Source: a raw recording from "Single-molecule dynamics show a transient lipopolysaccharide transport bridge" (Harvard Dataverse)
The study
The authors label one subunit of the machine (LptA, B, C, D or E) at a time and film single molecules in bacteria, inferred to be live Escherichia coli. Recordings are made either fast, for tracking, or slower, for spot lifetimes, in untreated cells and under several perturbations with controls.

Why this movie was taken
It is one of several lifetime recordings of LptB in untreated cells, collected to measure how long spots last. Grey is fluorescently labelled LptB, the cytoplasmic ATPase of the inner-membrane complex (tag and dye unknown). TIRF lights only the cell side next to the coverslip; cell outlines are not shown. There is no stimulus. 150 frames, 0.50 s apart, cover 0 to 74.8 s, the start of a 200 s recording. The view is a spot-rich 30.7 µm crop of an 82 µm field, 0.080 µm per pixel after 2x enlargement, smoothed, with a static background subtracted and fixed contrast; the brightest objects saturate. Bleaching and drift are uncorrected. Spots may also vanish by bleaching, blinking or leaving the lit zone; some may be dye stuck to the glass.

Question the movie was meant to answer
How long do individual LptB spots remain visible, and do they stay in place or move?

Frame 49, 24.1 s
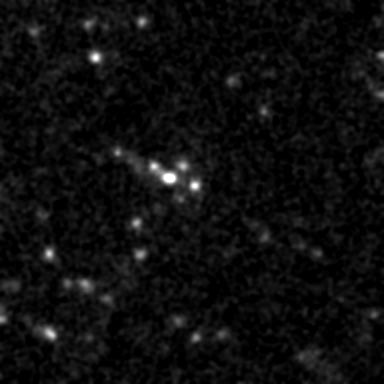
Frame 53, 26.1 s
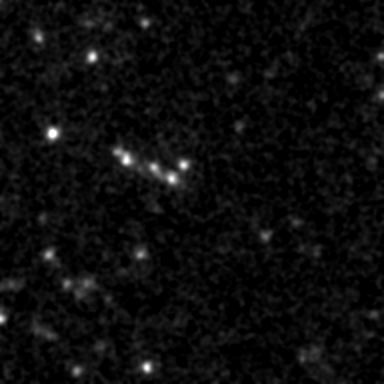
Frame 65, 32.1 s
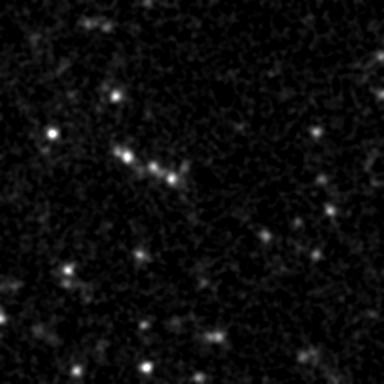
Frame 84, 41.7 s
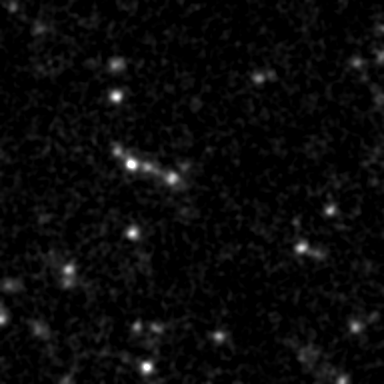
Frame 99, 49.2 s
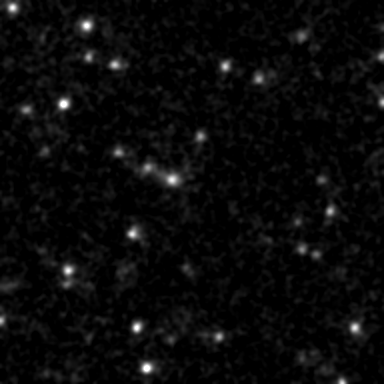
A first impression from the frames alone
An apparently empty place is occupied by LptB twice, about 32 s apart, at almost the same position. Seen: the bright copy present at 22.1-24.6 s (clear at 23.1 and 24.1 s) and the one that stops at 56.2-60.7 s (clear at 57.2 and 59.7 s) sit within about 0.1 µm of each other by eye. The sampled frames between them show nothing compact there. The notes treated these as unrelated short stays. Both last only a few seconds. Inference: this could be a fixed capture point, such as an outer-membrane LptD/E site or waiting LptA bridge that hosts successive LptB complexes. It could also be one stationary label with a very long dark state, or a sticky patch on the glass. A reused docking site would mean that bridges re-form at persistent outer-membrane partners.

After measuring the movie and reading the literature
A spot vanishes, then returns in place
In one recording, a glowing copy of a bacterial transport protein vanishes and about 31 seconds later a spot lights up at the same point within about 40 nanometres, which one dye switching off and on explains at least as well as a second protein docking there.

An LptB spot leaves and a spot returns to the same point. Did a second protein dock there, or did one label go dark? The tests that would decide this (fixed cells with the same label, a second colour on LptD, loss of the partner) cannot be run on these files, so the cause stays untested.

What is seen is one site with two stays. The spot lasts six frames (45-50), is dark for 62 frames, about 31 s, and a spot is back for about eleven (113-123). Fits place the stays 20 nm apart, and drift leaves at most about 40 nm. They are the same point within error.

Across six movies and 767 stationary stays, 7 pairs return within 80 nm after a truly dark gap of at least ten frames. Local chance predicts 0.42 to 0.75, depending on the ring used, and other thresholds give 4-9 against 0.16-1.17. Two are in the main movie, three in one LptB movie, one in another, and one in the LptC movie; a third LptB movie and the LptA movie have none. So returns are above local chance but rare, and several are untidy. The counts are too small to compare subunits, and cell edges were not modelled.

For the focal site, the frame before stay 2 is dark (z -0.4). Simulated movers added to real noise would have shown in at least 92% of runs up to 0.3 µm²/s and in about 75% at 1 µm²/s, but in only 20-65% at 3-10 µm²/s. A complex travelling slowly in the membrane is therefore unlikely to have arrived there; fast cytosolic LptB remains possible. Of the 7 returns, 5 begin with no excess light and 2 do not. Dyes are known to come back after long-tailed dark times (PMC7536177), though the dye here is unknown and 31 s is long.

Evidence against a pure dye effect should be weighed too. Stay 1 begins amid diffuse light, and precursor light before LptB onsets is commoner than its control (about 20 against 8 of 119). Some stays are real captures; stay 1 may be one, after which the same label went dark and returned.

Processing is unlikely to be the source: static subtraction, smoothing and fixed contrast cannot switch one spot. They do limit precision and clip amplitudes. The crop was chosen to be spot-rich and only 150 of 400 frames are shown, so frequencies are not those of the whole recording.

I give the same label about 58%, a second capture 18%, glass 15%, the rest small. The source paper could not be opened; the record does not mention reuse.

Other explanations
(1) A second LptB captured at a persistent partner, about 18%. For: enrichment; diffuse light before stay 1. Against: no visible approach or departure in stay 2, so the newcomer would have to be fast, dark or from outside the lit zone.
(2) Sticky glass or stuck dye, about 15%. For: the site is at the end of the visible string and cell outlines are not shown. Against: diffuse light around stay 1. Not testable here.
(3) One immobile molecule leaving and re-entering the lit zone, about 5%. Against: abrupt steps while neighbours continue.
(4) Chance overlap, about 4%. Six movies: 7 strict returns against 0.42 expected from pairs 3-8 px apart and 0.56-0.75 from closer rings (3-5, 2-4, 1.5-3 px). Changing thresholds gives 4-9 observed against 0.16-1.17 expected, roughly 6- to 25-fold. Main movie 2 against 0.036 (p = 6e-4). Limits: cell edges are not modelled, and the case was picked after being seen.
(5) Processing: static background subtraction, smoothing and fixed contrast cannot switch one spot on and off; neighbours evolve normally through the gap.

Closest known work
Nearest opened: PMC7536177 (passages read). Same: single immobile fluorophores, including PA-JF549, reappear at one point after dark gaps with a long tail. Different: purified labels on a supported bilayer, 2 ms exposures, no Lpt protein. What is left as new is only that the same pattern occurs in these LptB movies above local chance, with a 31 s example.
PMC10842706 (source; tried, not readable): same data; title says the bridge is transient; site reuse unknown to me.
PMC5852019 (passages read): inner-membrane TolA is slowed when colicin links it to outer-membrane proteins. Same: an outer-membrane partner restricts an inner-membrane protein. Different: another machine, no repeated occupancy of one site in the passages read.
PMC3637615 (passages read): OmpA shows no long-range diffusion, so fixed outer-membrane sites are plausible. Different: FRAP, not LptD.
PMC12498426 (passages read): cites the source paper and calls bridge interactions transient; nothing on reuse in the passages read.
PMC10794137 (opened): no match for the search words.
PMC13742822 (opened; abstract only): structures of the bridge junction in Pseudomonas; no reuse.
PMC5147803 (not opened; seen in search): TonB and FepA mobility.

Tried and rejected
A Gaussian fit without masking saturation gave unstable amplitudes; replaced in a check. Accumulated frame-to-frame drift was noisy; replaced by spots spanning both windows. Raw same-point pairs (9-33 per movie, gaps of at least 10 frames) were not counted as reuse because many may be dim spots flickering across threshold; the dark rule leaves 7.
Results against my reading: of the 7, the other3 site at (303,216) rises again inside its gap and other3 (249,318) has spikes; the other6 pair has unequal amplitudes (103, 43); two second stays and three first stays begin with excess light; the second main site has excess light after its first stay (0.49 of stay signal, z 5.5), which may be a partial last frame. Closer rings raise the chance expectation from 0.42 to 0.75. My earlier simulation averages overstated power at D = 1 and above; a check replaces them. My earlier statement that nearly all the excess survives longer gaps was too strong: 4 of 7 exceed 40 frames.
A folder other8 was on disk and was decoded in a check, but I did not analyse it.

